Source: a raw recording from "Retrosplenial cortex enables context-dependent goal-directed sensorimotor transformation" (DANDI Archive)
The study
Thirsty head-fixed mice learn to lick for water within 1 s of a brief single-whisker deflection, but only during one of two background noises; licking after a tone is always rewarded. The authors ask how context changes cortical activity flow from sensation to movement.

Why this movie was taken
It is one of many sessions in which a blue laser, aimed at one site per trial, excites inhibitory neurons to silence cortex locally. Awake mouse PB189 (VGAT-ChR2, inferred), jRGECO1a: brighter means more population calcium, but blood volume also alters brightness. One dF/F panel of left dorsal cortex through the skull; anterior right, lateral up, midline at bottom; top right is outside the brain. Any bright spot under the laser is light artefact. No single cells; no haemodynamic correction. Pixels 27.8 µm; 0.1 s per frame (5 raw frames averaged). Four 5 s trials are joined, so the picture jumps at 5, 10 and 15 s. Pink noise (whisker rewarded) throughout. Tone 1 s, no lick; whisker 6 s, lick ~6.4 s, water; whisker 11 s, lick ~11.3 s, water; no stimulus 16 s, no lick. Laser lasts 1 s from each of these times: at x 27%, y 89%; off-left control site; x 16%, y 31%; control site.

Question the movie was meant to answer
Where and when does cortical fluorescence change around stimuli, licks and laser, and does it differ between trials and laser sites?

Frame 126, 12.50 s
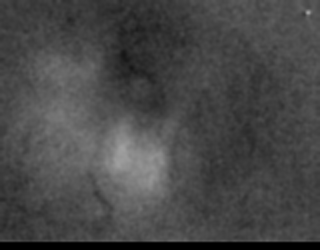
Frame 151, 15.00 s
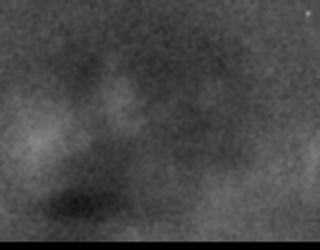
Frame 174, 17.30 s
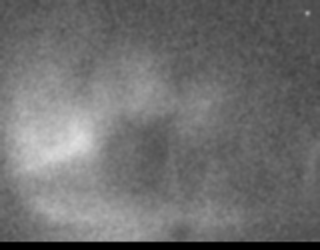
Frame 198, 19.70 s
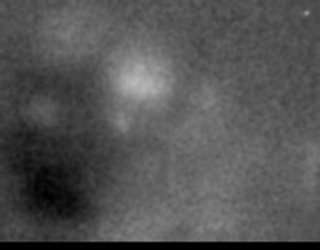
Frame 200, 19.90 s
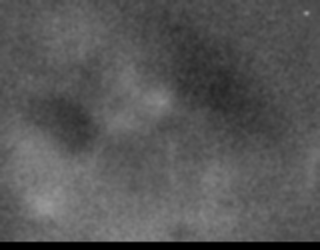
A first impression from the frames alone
Posterior cortex alternates on and off at similar times after laser onset in three trials, including two with the laser off the brain. Seen, combining the frames and notes: with laser onset as zero, visual or medial posterior cortex is high at about 0.3-0.4 s, low at 0.5-0.6 s, at least partly recovered at 0.6-0.7 s and low again at 0.8-0.9 s. This holds in the off-brain whisker trial (6.3, 6.6, 6.7, 6.9 s), the lateral-visual laser trial (medial visual cortex: 11.3, 11.5, 11.6, 11.8 s) and the off-brain no-stimulus trial (16.4, 16.5, partial recovery, 16.8 s). The notes treated each sequence as a spontaneous pause. Known: awake mouse visual cortex has a 3-6 Hz rhythm of firing and brief pauses [PMC6367010]; this cycle of about 0.3-0.4 s lies near or just below that band. Inference: the mouse may see the laser, and the light may reset or trigger a thalamocortical alternation. The off-brain laser would then not be a neutral control, and part of the dimming beside an on-brain laser could be visual. Similar swings without light (7.9-8.4 s) and 0.1 s sampling make chance alignment possible.

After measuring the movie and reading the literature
Visual cortex brightens when an off-brain laser stops
In five of five trials in which two mice did not lick, visual cortex ran dimmer while a blue laser was aimed beside the brain as a control and brightened as it stopped, while a faster flicker in step with the laser is suggested by only a few trials.

The first reader saw visual cortex switch on and off at similar times after laser onset in three trials and suspected that the mouse sees a laser meant to be neutral. The swings are real and shaped like visual cortex, but their shared timing is not established: phase coherence equals shuffled data, two of the trials contain a whisker stimulus and licking, and large swings also occur without laser.

A simpler effect is better supported. In 5 of 5 trials with the laser off the brain and no licking, from two mice, visual cortex averages lower during the laser second than before it and rises by 3.6% on average at laser end; no shuffle of 10,000 did so. Three of the five had no whisker or tone (steps 4.7, 5.2, 3.8). The dimming is slight in one trial, another was already falling, and only three clearly overshoot the later level. Five licking off-brain trials show no step on average, and a calcium-insensitive mouse shows none, so an optical artefact is unlikely.

A laser-locked fast sequence is only suggestive. Four trials in two other movies agree strongly (p=0.00002), yet two also had a whisker deflection. The two no-stimulus trials alone give p=0.011, and the main movie's own no-stimulus trial fails unless moved one frame earlier. Laser spots show the nominal clock is about 0.1 s early, but that does not prove a one-frame offset.

The cause is untested. Blue laser light can drive mouse visual cortex without opsin, and movement abolishes its 3-6 Hz rhythm, matching the missing step in licking trials. Yet one anterior on-brain laser gave neither dip nor step, and on-brain no-lick trials share no sequence (p=0.89), which speaks against simple vision. Stray photoinhibition fits equally: the control site adjoins visual cortex, such inhibition spreads beyond 1 mm and rebounds, and lasers on visual or retrosplenial cortex give similar steps. Galvo sound and arousal remain.

The source passages use off-brain trials as reference and describe no visual-cortex effect. The nearest paper opened, PMC11543908, already shows off-target laser responses in visual cortex; what is left is dimming and an offset rise in an off-brain control.

Limits: the no-lick subset was chosen after looking, three of five trials come from one session, the display floor clips the deepest dips, and 10 frames/s samples 4 Hz poorly. Averaging all off-brain catch trials at 50 Hz in VGAT-ChR2 and opsin-free jRGECO1a mice, with and without ambient light, would decide it.

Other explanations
1. Chance alignment of spontaneous pauses: accepted for the three trials as first claimed; about 10% for the offset step (0 of 10,000 shuffles, but no-lick subset chosen after looking, two mice, three trials from one session).
2. Whisker stimulus, not laser, sets the fast sequence: possible in two of the four independent trials and in lick trials; cannot explain the offset step in three no-stimulus trials. About 20% for the fast sequence.
3. Stray light on ChR2 interneurons: about 35% for the step.
4. Seen light: about 35% for the step.
5. Galvo sound, eye closure, whisking or arousal: about 15%, untestable here. Sound can suppress V1 in the dark (PMC6544434, abstract only).
6. Optical or processing artefact: about 3%. Visual-area shape, flat image corner, no tdTomato step, pulses interleaved with frames. Clipping flattens dips and would not create them.
7. Blood volume: about 2% as sole cause of the step; it may add to the slow rise, as no correction was applied.

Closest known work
Nearest: PMC11543908 (opened, passages): in-brain 473, 594, 637 nm light without opsin excites contralateral visual cortex in darkness; ambient light abolishes the 473 and 594 nm effect. Same: stray laser light changes visual cortex. Left as new: dimming plus offset rise with the beam off the brain, in a task's reference condition, in 5/5 no-lick trials.
PMC6892606 (opened, passages): VGAT-ChR2 photoinhibition acts beyond 1 mm and rebounds for hundreds of ms. Same signature; on-brain light.
PMC6367010 (opened, passages): V1 3-6 Hz rhythm, abolished by movement, blocked by visual stimulation, often rebounding after visual offset. Here alternation is during light.
PMC12894671 (opened, passages): spontaneous and visually evoked 5-Hz oscillation in V1 and retrosplenial cortex; voltage imaging, deliberate stimulus.
PMC4686123 (opened, passages): retinal activation by optogenetic light; behaviour and ERG.
PMC12369306 (opened, passages): rebound in V1, anaesthetised.
PMC8018737 (abstract only): familiar stimuli induce 5-Hz V1 oscillations.

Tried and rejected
Phase coherence on the three named trials: not above shuffled. Main trial 2 as template: V1 ranks 2-22 of 41. PB187 template on PB189: rank 1 in rec_16214131 t2, but 29 in main 4, 9 in main 2, 21 and 31 in the lick trials rec_16214131 t1 and t4. Common-time scan: agreement of the five no-lick trials peaks at the window starting at index 11 (1.14) and is at most 0.48 elsewhere. First swing detector was faulty, fixed in a check. Left-edge gradient: flat over visual cortex then falling, not decisive. Excerpting and averaging: five-frame averages at 10 frames/s sample 4 Hz poorly and could distort a rhythm near 5 Hz; baseline subtraction is constant per pixel and cannot create a time-locked step; trials were selected excerpts, not all trials. Einstein et al. 2017 not returned by search, known only through PMC6367010.

